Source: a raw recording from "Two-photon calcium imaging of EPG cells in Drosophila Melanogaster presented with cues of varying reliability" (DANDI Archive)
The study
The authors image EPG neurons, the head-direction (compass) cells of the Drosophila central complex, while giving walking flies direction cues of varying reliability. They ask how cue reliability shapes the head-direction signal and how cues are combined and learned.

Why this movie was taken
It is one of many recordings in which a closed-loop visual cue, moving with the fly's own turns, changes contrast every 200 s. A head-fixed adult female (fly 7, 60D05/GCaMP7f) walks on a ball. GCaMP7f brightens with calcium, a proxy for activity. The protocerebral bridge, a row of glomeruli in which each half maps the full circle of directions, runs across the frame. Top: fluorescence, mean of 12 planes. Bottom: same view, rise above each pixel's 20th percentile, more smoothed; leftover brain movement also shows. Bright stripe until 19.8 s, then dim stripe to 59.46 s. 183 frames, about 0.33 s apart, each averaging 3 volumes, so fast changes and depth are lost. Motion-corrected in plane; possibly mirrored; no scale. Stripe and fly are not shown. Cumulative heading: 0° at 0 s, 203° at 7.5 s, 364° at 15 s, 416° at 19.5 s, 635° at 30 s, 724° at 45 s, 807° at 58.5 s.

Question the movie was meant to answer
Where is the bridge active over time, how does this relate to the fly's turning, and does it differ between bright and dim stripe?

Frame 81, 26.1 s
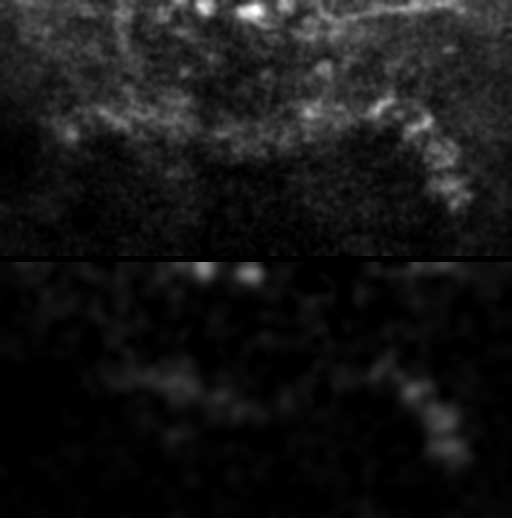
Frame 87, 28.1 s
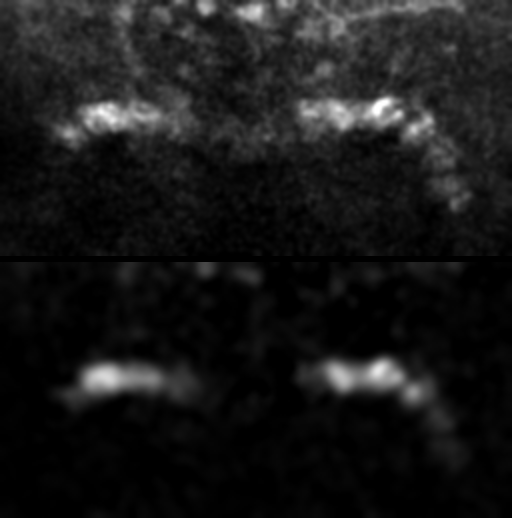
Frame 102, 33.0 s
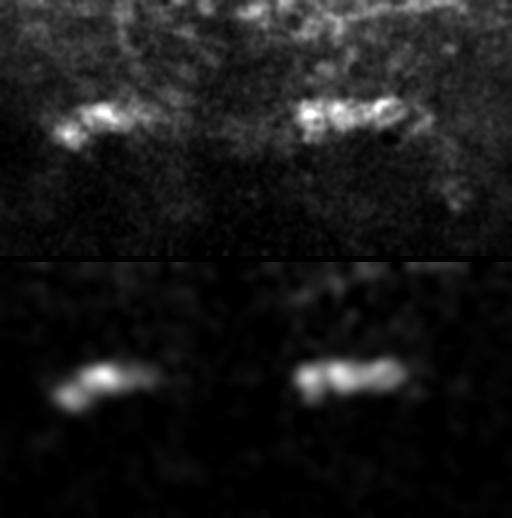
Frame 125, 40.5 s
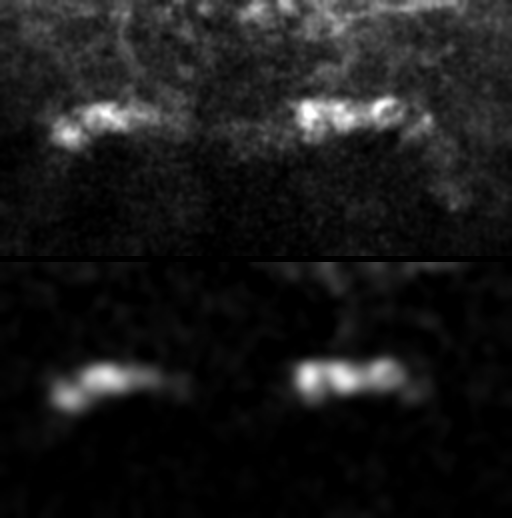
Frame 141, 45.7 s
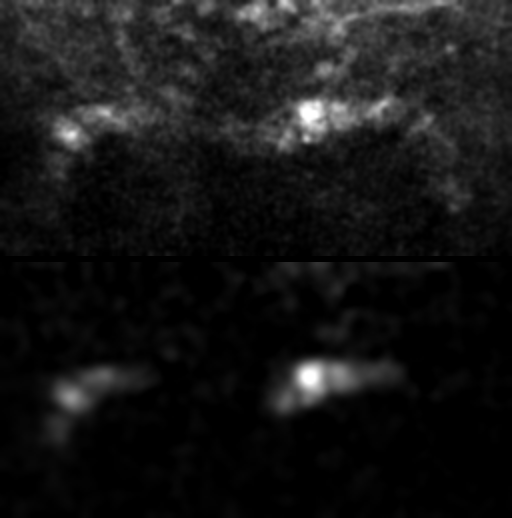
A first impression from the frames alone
Bump swings almost rhythmically, every 2.0-2.6 s, around one heading under the dim stripe. The sixth glomerulus peaks or strengthens near 33.0, 35.6, 37.9, 40.5, 42.8 and 44.8-45.7 s, with backward positions between (34.0, 37.2, 38.9-39.2, 43.8-44.1 s). The other copy moves with it, so the heading estimate itself swings. My notes treated these as separate slips and did not remark on the regular spacing. A cycle this short is faster than heading sampled every 1.5 s can resolve, so the apparently unmatched swings may be real turns hidden by sampling, for example corrective turns around a goal heading. An internally generated swing of the attractor would be the more surprising alternative. Six maxima are few, and chance regularity is possible.

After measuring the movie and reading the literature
Compass signal wobbles, but without clear rhythm
While a fly held roughly one direction, the heading signal in its brain really swung back and forth by tens of degrees, but no more regularly than chance; it followed the larger recorded turns, while most of the faster swings cannot be matched to a turn with the heading data available.

EPG neurons carry the fly's heading as a bump of activity, repeated in each half of the protocerebral bridge. The first reader saw both copies swing about one position from 33 to 46 s under the dim stripe, with an even 2.0-2.6 s spacing, and asked whether these were turns hidden by coarse sampling, goal corrections or an internal rhythm.

The test that would decide, full-rate ball yaw, cannot be run here. The causes of the fast swings therefore stay open.

The swings themselves are real. The two halves, decoded separately, agree at r=0.93 with an s.d. of 17°, and in-plane displacement does not follow the phase. The heading estimate itself moves.

The rhythm is not established. There is an excess at 0.41 Hz, but temporally correlated noise with no clock matches the largest peak 43-47% of the time. A few of many tests lean toward a rhythm (p=0.04-0.07, uncorrected), most do not. A 20° oscillation would have been found 86% of the time, a 10° one only 14%. None of five other flies shows a peak, but adding a 20° oscillation to them was detected in only 2 of 40 trials, so they say little. The excerpt was chosen because it looked regular.

How does the bump relate to turning? It follows the larger turns: 6 of 6 sampled heading steps of 20° or more in 28.5-52 s have bump steps of the same sign, and r=0.82 over all 15 steps at 0.2 s lag. The lag agrees with the roughly 200 ms stated for EPG calcium, and the gain is about 0.55. Below 20° there is no correlation (n=9), and only 6 of 19 half-swings have a matching change in sampled heading. At 46.5-51 s sampled heading is nearly constant while the bump falls about 50° and rises 82°; at 31.5 s heading dips and the bump scarcely follows.

These mismatches do not show that the bump moved alone. Sampling the bump itself every 1.5 s loses 12-14° of its 17° s.d., so brief turns would be missed. I lean to unsampled turns (55%) over jitter of the compass (35%), as inference only. Whether any turn corrects toward a goal is untested.

A compass that follows turns at short lag with imperfect tracking is known and is the premise of the source paper. What remains is an irregular wobble in one fly, whose fast part awaits the authors' own 50 Hz record.

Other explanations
1. Bump jitter without turning, as the main source of the fast swings (about 35%). For: 13 of 19 half-swings unmatched; at 46.5-51 s sampled heading stays within 14° while the bump falls about 50° and rises 82°. Against: those swings lie between heading samples; larger turns are followed (6 of 6). Jitter may also mix with turns.
2. Rhythmic corrective turning around a goal (about 6%). For: 0.41 Hz is the largest excess in 27.5-52 s; a few tests at p=0.04-0.07. Against: whole-band p=0.43-0.47, interval regularity mostly ordinary. Goal-directedness untested.
3. Internal attractor rhythm without turning (about 3%). Against: same statistics. Other flies do not help, since power there is low.
4. Motion, focus or brightness artefact (about 3%). Against: the two copies move together and phase does not follow displacement. Axial motion cannot be measured in a plane average.
Processing: averaging 3 volumes weakens fast changes and could fold some above 1.5 Hz into this band (untested); the mean of 12 planes hides depth. Neither easily gives 15-70° coherent swings. Choosing this excerpt after seeing the swings favours apparent regularity.

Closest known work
Nearest: PMC5440168 (opened, passages): E-PG bump tracks heading on a ball with some drift; P-EN cells respond about 125 ms after turns. Same: imperfect tracking of turns at short lag. Left as new: only the unexplained fast swings of one fly, cause untested.
PMC12321575 (opened, passages): source paper, same data; tracking and offset variability by cue, no seconds-scale swing analysis found.
PMC10881393 (opened, passages): about 200 ms delay from heading change to EPG calcium in the bridge; corrective turns toward a goal. Same lag; no regular swinging in passages read.
PMC10881397 (opened, passages): model in which steering overshoots and oscillates about the goal if gain is too high. Resembles the corrective-rhythm reading; a model, and the rhythm is not established here.
PMC4205811 (not opened, abstract): saccadic turns of about 15° in walking flies. PMC13641763 (not opened, abstract): ant scanning model with oscillators.

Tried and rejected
Rhythm by periodogram with two noise fits and by interval regularity at ten settings: not established. In-plane motion and background brightness: rejected. Matching each half-swing to sampled heading: 6 of 19, so my first version's claim that the bump mainly follows turns was narrowed to the larger turns. Other flies as negative controls for the rhythm: low power. Bump speed against amplitude as a sign of hidden turning: r=-0.21 here, -0.53 to -0.01 elsewhere, uninformative. Single-glomerulus brightness: mixes amplitude with position. Searches for EPG rhythms: no direct match.

